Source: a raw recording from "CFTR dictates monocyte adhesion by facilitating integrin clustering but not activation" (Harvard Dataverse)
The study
The authors ask how CFTR, the channel mutated in cystic fibrosis, affects monocyte adhesion and the integrins involved. This part of the archive holds flow-chamber recordings from three days, with or without the chemokine CCL2 and with 0, 10 or 50 uM CFTR inhibitor.

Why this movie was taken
It is one of many fields recorded to compare these conditions; it was not chosen for what it shows. Here monocytes (source not recorded; human blood monocytes elsewhere in the study) were treated with 10 uM inhibitor (compound and timing not recorded), with CCL2; no addition during filming is recorded. The paper describes a chamber coated with P-selectin and ICAM-1. Single greyscale transmitted-light view with DIC-like relief; nothing is fluorescent, so integrins cannot be seen. Dark bands at top and bottom appear to be channel walls. Flow is right to left (inferred from motion); shear stress and time since flow began are unknown. 512 x 512 px, about 0.97 um per pixel (inferred); 30 raw frames, 0.1 s apart (inferred), 0 to 2.9 s, without registration or shading correction. "Adherence" names the assay, not each cell's behaviour. Cell density varies between fields, and the clip is too short to judge lasting adhesion.

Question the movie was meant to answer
Under flow, which monocytes stay in place and which move, and how, with CCL2 and 10 uM CFTR inhibitor?

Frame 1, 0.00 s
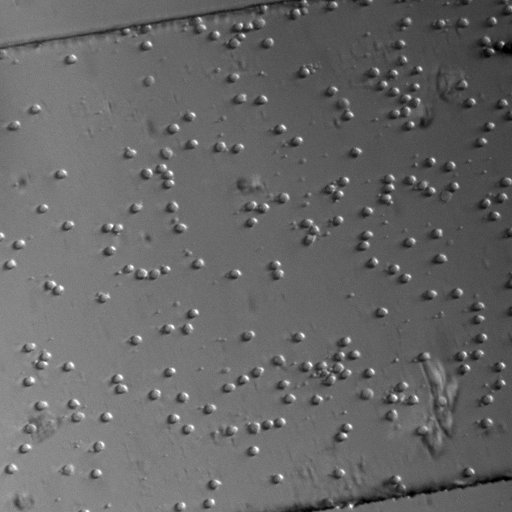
Monocytes are being carried by flow over a floor that stands in for inflamed endothelium, coated, according to the paper, with P-selectin and ICAM-1. In established models, PSGL-1 on the monocyte forms brief, fast-breaking bonds with P-selectin, so the cell tethers and rolls. CCL2 then signals through CCR2, so that β2 integrins such as LFA-1 activate and cluster, grip ICAM-1 and arrest the cell (PMC13685610). How fast this happens is less certain: in a monocytic line, a 0.1 s contact with CCL2 strengthened adhesion to VCAM-1 but not to ICAM-1 (PMC3656870). The experiment asks whether blocking CFTR, here with 10 µM inhibitor, shifts the balance between passing, rolling and arrest.

About 200 monocytes already populate the floor between the channel walls, so accumulation began before filming. Nearly all are round, about 11 µm across and sharply refractile, with no obvious spreading or trailing tail; they have probably not begun to crawl, whether rolling or newly arrested. Many sit in pairs, short chains or clusters, perhaps because captured cells snag others through PSGL-1 and L-selectin, although chance or uneven coating could do the same. A few paler, flatter-looking cells may lie at another height or be damaged, and the tiny particles among them could be platelets or debris. One frame cannot separate held cells from rolling ones; displacement over the next 2.9 s must do that.

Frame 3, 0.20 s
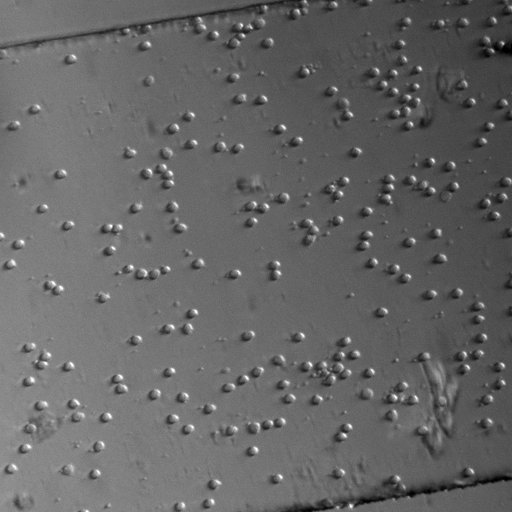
Selectin-type rolling is probably already under way in a minority of monocytes, while most are held over this interval. The majority keep their positions to within a fraction of a micrometre, but about two dozen scattered cells creep downstream by 0.5 µm or more in 0.2 s, mostly near 3 to 6 µm/s. A cell of this size carried freely beside the wall would typically travel at hundreds of µm/s, so these cells must be braked by bonds that keep breaking at the rear and reforming at the front. PSGL-1 on P-selectin fits, though weakly engaged β2 integrins could add drag.

In one mid-channel pair, the lower monocyte is the fastest of these, advancing about 2 µm across both steps while its upper partner moves only about 0.5 µm. The two are therefore not rigidly joined, and each answers mainly to its own bonds with the floor. Stillness for 0.2 s does not prove integrin arrest, because a rolling cell can pause that long between bond ruptures.

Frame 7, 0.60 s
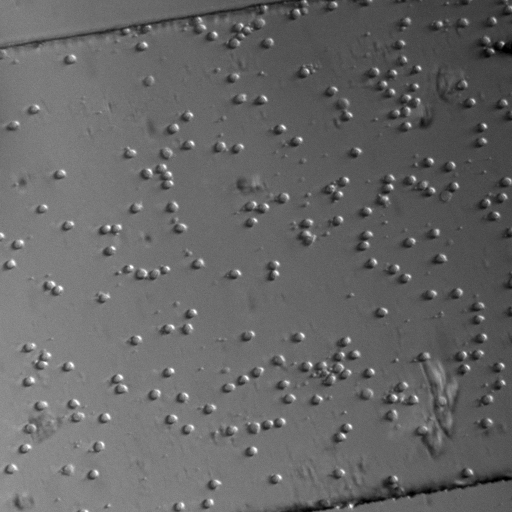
The moving monocytes separate into different speeds, as expected if each cell's brake is a small, changing set of bonds. Most cells still hold position. About twenty scattered ones advance more than 1 µm in 0.4 s, mostly 1 to 3 µm, matching the earlier slow creep. Near the upstream end of the channel, the upper cell of a loose pair travels about 7 µm (roughly 17 µm/s on average), speeding up and then slowing, while its neighbour stays put. This stop-and-go motion fits PSGL-1–P-selectin bonds rupturing faster than they are replaced, until new ones catch the cell.

In a mid-field cluster, one monocyte moves about 9 µm downstream and partly across its lower neighbour, which barely moves. Contact with that cell may steer or brake it, possibly through PSGL-1 and L-selectin, but overlap alone does not show adhesion.

The mid-channel pair still moves unequally: its lower cell advances about 2 µm and its upper cell only about 0.6 µm. The difference in grip therefore outlasts a single pause, and touching cells under nearly the same flow keep separate brakes. None of the moving cells has clearly arrested yet.

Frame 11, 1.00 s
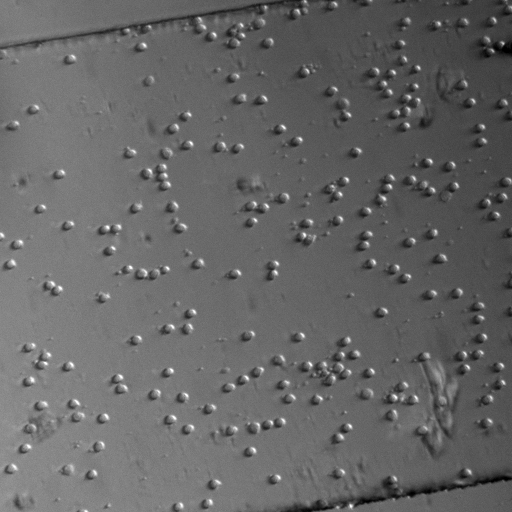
Rolling monocytes are now shifting between fast and slow phases, as expected when a few bonds set each cell's speed. In the mid-field cluster, the monocyte that had overlapped its lower neighbour moves about 4 to 5 µm further, mostly in the first 0.2 s, and then slows beside it. The neighbour barely moves, so contact did not hold the roller back for long. The slowing could reflect new floor bonds or residual cell-cell drag.

The upper cell of the loose upstream pair also drops from about 17 to roughly 5 µm/s, possibly because more PSGL-1–P-selectin bonds now share the load. This is not yet arrest.

In a short chain farther downstream, the middle cell advances about 4 µm and the lowest about 3 µm, while the top cell stays put. Neighbours under similar flow therefore differ in their grip. Most monocytes remain in place, but the β2-integrin state behind that hold cannot be seen.

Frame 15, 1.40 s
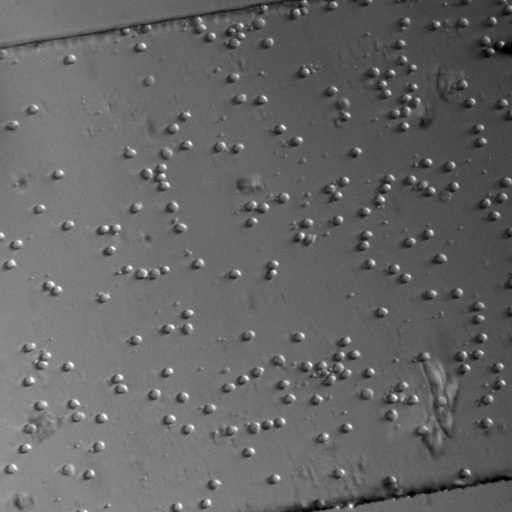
One monocyte now loses its grip and is caught again, a more abrupt change than the creeping seen so far. Near the lower wall, the lower cell of a close pair, which had crept only about 3 µm in the first second, jumps about 13 µm downstream within 0.2 s while its partner stays put. It is smeared midway, so it was moving fast during exposure and may have lifted slightly. By 1.2 s it is sharp and round again, but it does not stop fully: it creeps a further 1 to 1.5 µm by 1.4 s, close to a slow rolling pace.

Its last load-bearing bonds probably ruptured, leaving flow to carry it at roughly 65 µm/s or more until new PSGL-1–P-selectin bonds caught it. A stretching membrane tether could also allow such a jump and slowing. The continued creep argues for recapture into rolling rather than integrin arrest.

Elsewhere most cells keep their places and a minority creep. The middle cell of the downstream chain advances about 2 µm, still ahead of its neighbours' pace.

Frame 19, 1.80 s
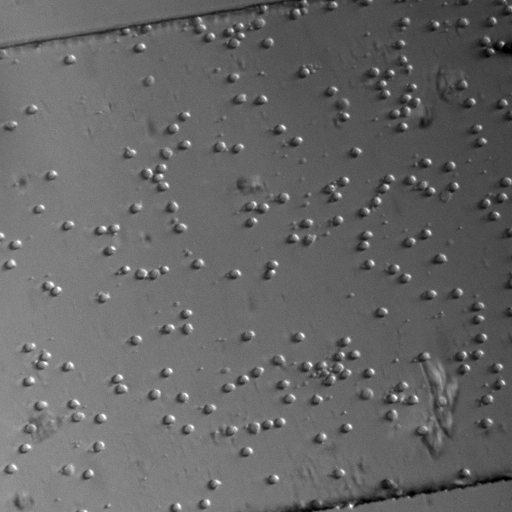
Pauses now prove reversible in several monocytes, as expected while rolling bonds still carry the load. In the mid-field cluster, the cell that had slowed beside its neighbour (apparently the same one) creeps for about 0.2 s, then speeds up and is about 6 µm farther downstream by 1.8 s. It is briefly softened at 1.7 s, probably by faster motion or a slight lift, while the neighbour stays put. The earlier slowing was therefore not stable arrest; a shared bond probably failed and shifted its load onto the others.

A lone monocyte farther downstream, which had crept at about 2 µm/s, speeds up after 1.5 s and covers about 6 µm in uneven steps by 1.8 s, near 20 µm/s, so release needs no contact with another cell. Conversely, the third cell of an upstream string advances about 3 µm by 1.7 s and then slows to a few µm/s. Small granules on its flank swing from the upstream toward the downstream side as it advances, as expected if the cell is turning, though they could also be loosely attached and drifting with the flow.

Most monocytes still hold, consistent with β2-integrin grip or dense selectin bonding, which these images cannot separate.

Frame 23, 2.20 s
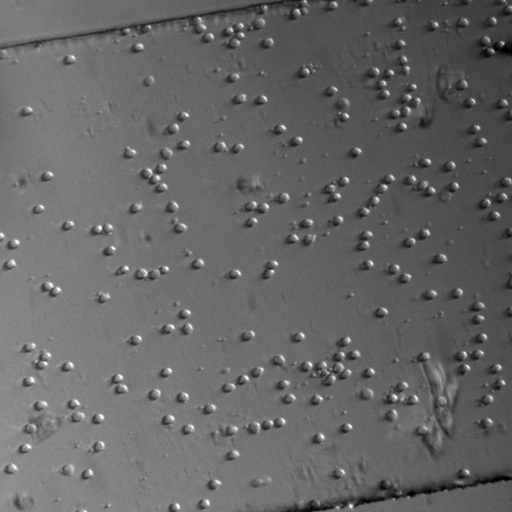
Near the lower wall, a lone monocyte goes from slow creep to near-free drift and back within about 0.2 s, as if very few bonds carried its load. It had been creeping at about 3 to 4 µm/s and moves only about 1 µm from 1.8 to 2.0 s; it then appears as a faint double image at 2.1 s and is sharp again by 2.2 s, about 13 µm downstream. The two ghosts match its start and end positions, so it probably crossed within one exposure, at 130 µm/s or more. Rupture of its last PSGL-1–P-selectin bonds followed by recapture, or a stretching tether, would explain this.

A second monocyte nearby creeps about 6 µm by 2.1 s, then smears downstream at 2.2 s; whether it is recaptured is not yet visible. Toward the upper wall, a third cell that had shifted less than 2 µm in 2.0 s slips about 6 µm between 2.1 and 2.2 s. Release can thus follow either creeping or near-complete rest, and quiet holding alone does not identify integrin arrest. Most monocytes, including nearby chains, still hold under the same flow, so their attachments are stronger or more numerous.

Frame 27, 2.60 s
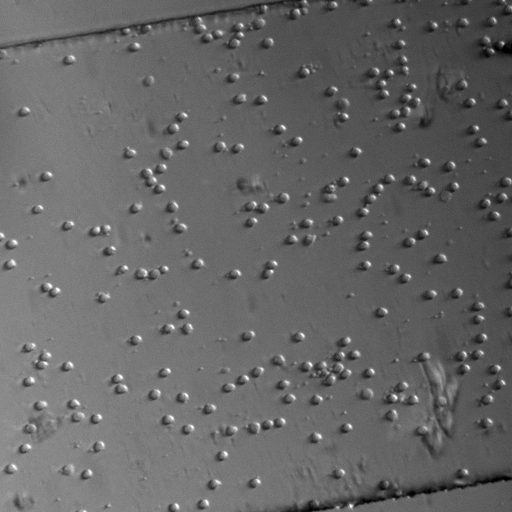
The fast-moving monocyte near the lower wall is caught again, completing another release–recapture cycle. Smeared at 2.2 s, it is sharp by 2.3 s, about 10 µm beyond its position at 2.1 s, and then moves only about a micrometre to 2.6 s. New PSGL-1–P-selectin bonds probably caught it; 0.3 s is still too short to infer integrin arrest.

The lone monocyte that had slipped 13 µm just before is released a second time: it steps about 3 µm, slows by 2.4 s, smears at 2.5 s and is sharp again by 2.6 s, about 7 µm beyond its pause. One cell thus failed and was recaptured twice within about half a second, so it probably hangs on very few bonds, and a brief hold does not predict firm attachment.

Other monocytes also move: one beside the upper wall advances about 9 µm, mostly after 2.4 s, and one in the mid-field cluster advances about 4 µm and is softened at 2.6 s, probably still slipping. In a diagonal chain upstream, the two middle cells creep about 3 to 4 µm while both end cells hold, so contact does not make the chain move as one. Most monocytes remain in place.

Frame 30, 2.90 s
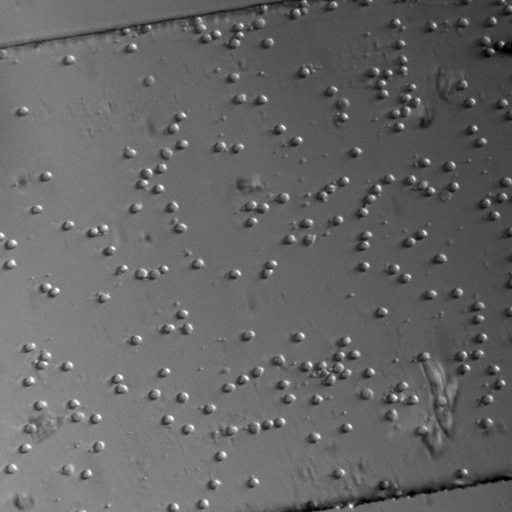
Two monocytes now slip and slow again, so the mixture of holding and intermittent rolling persists to the end. The mid-field monocyte that was softened at 2.6 s advances about 9 µm, more than 6 µm of it in the first 0.1 s, then sharpens beside its neighbours and barely moves from 2.8 to 2.9 s. In the upstream-to-downstream string farther along, one cell creeps until 2.7 s, blurs at 2.8 s and is clearer about 8 µm downstream by 2.9 s, while the cells around it move no more than about 1 to 1.5 µm. PSGL-1–P-selectin bonds probably ruptured and re-formed in both; whether the second has stopped is unknown.

Elsewhere a downstream pair creeps about 2 to 3 µm and a few single cells about 2 µm, but most monocytes hold. Over 2.9 s, nearly three quarters of the cells have stayed within a micrometre, consistent with CCL2-driven β2-integrin arrest or dense selectin bonding. Without a field given CCL2 alone, the inhibitor's contribution cannot be judged.

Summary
Monocytes resist flow through adhesive bonds with the P-selectin and ICAM-1 floor. In established models, short-lived PSGL-1–P-selectin bonds permit rolling, and CCL2 signalling makes β2 integrins activate and cluster to stop the cell on ICAM-1 (PMC13685610). About 200 cells were already on the floor at 0 s. Of 194 followed to 2.9 s, 142 (73%) stayed within 1 µm, 45 (23%) moved more than 4 µm, and only 7 fell between. Holding cells therefore form a group distinct from slow rollers.

Movement took two forms. Most movers crept, averaging about 2–6 µm/s with bursts to about 20 µm/s, far below the expected near-wall speed of an unbound cell. A few slipped abruptly and slowed again: about 13 µm at 1.0–1.2 s, 13 µm at 2.0–2.2 s, and several 6–10 µm steps from 2.1 to 2.9 s. Loss and renewal of a few load-bearing bonds probably explains both forms. Some cells that had seemed stopped later moved, so short pauses were not reliable arrest.

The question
The movie partly answers it. Comparing 0 and 2.9 s shows that most monocytes stayed in place, including most of the dense group toward the lower wall, while movers were scattered among them and crept or moved in stop-and-go steps. The 1.4 and 2.2 s frames show the results of abrupt slips. The same measurement in other fields from that day gives 7% and 9% of cells holding without CCL2 or inhibitor, 6% with 10 µM inhibitor alone, 20% with CCL2 and 50 µM, but 26% in a second field with CCL2 and 10 µM. CCL2 therefore probably favours holding, yet fields in one condition differ greatly, and without a CCL2-only field or known shear the inhibitor's effect cannot be judged. Lasting arrest and the receptors responsible remain unseen.

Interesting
1. Slips of about 6–13 µm, up to roughly a cell diameter, repeatedly ended in slowing, and one cell slipped twice in about half a second. Stretching membrane tethers or rapid bond renewal could catch these cells. I am confident of the slips, not the mechanism. Faster imaging with a membrane dye, with and without PSGL-1 blockade, would separate these.

2. A pair toward the downstream end advanced about 15 µm, but not in lockstep: the leading cell drew about 3 µm ahead by 1.8 s, then both sped up and the trailing cell closed most of the gap. The mid-channel pair simply separated (about 11 versus 4 µm). Coupling through L-selectin–PSGL-1 is possible in the first pair, with low confidence, because independent floor bonds could do the same. L-selectin blockade and paired tracking would test it.

3. In one upstream string cell, flank granules swung from the upstream to the downstream side as it advanced about 15 µm. This suggests true rolling rather than sliding, with low to moderate confidence, because loose granules could swing in the flow. Surface-bound beads would test it. Several paler, flatter-looking cells stayed in place throughout; they could be early spreading, damaged or another cell type, which CD14 labelling and a viability dye would distinguish.

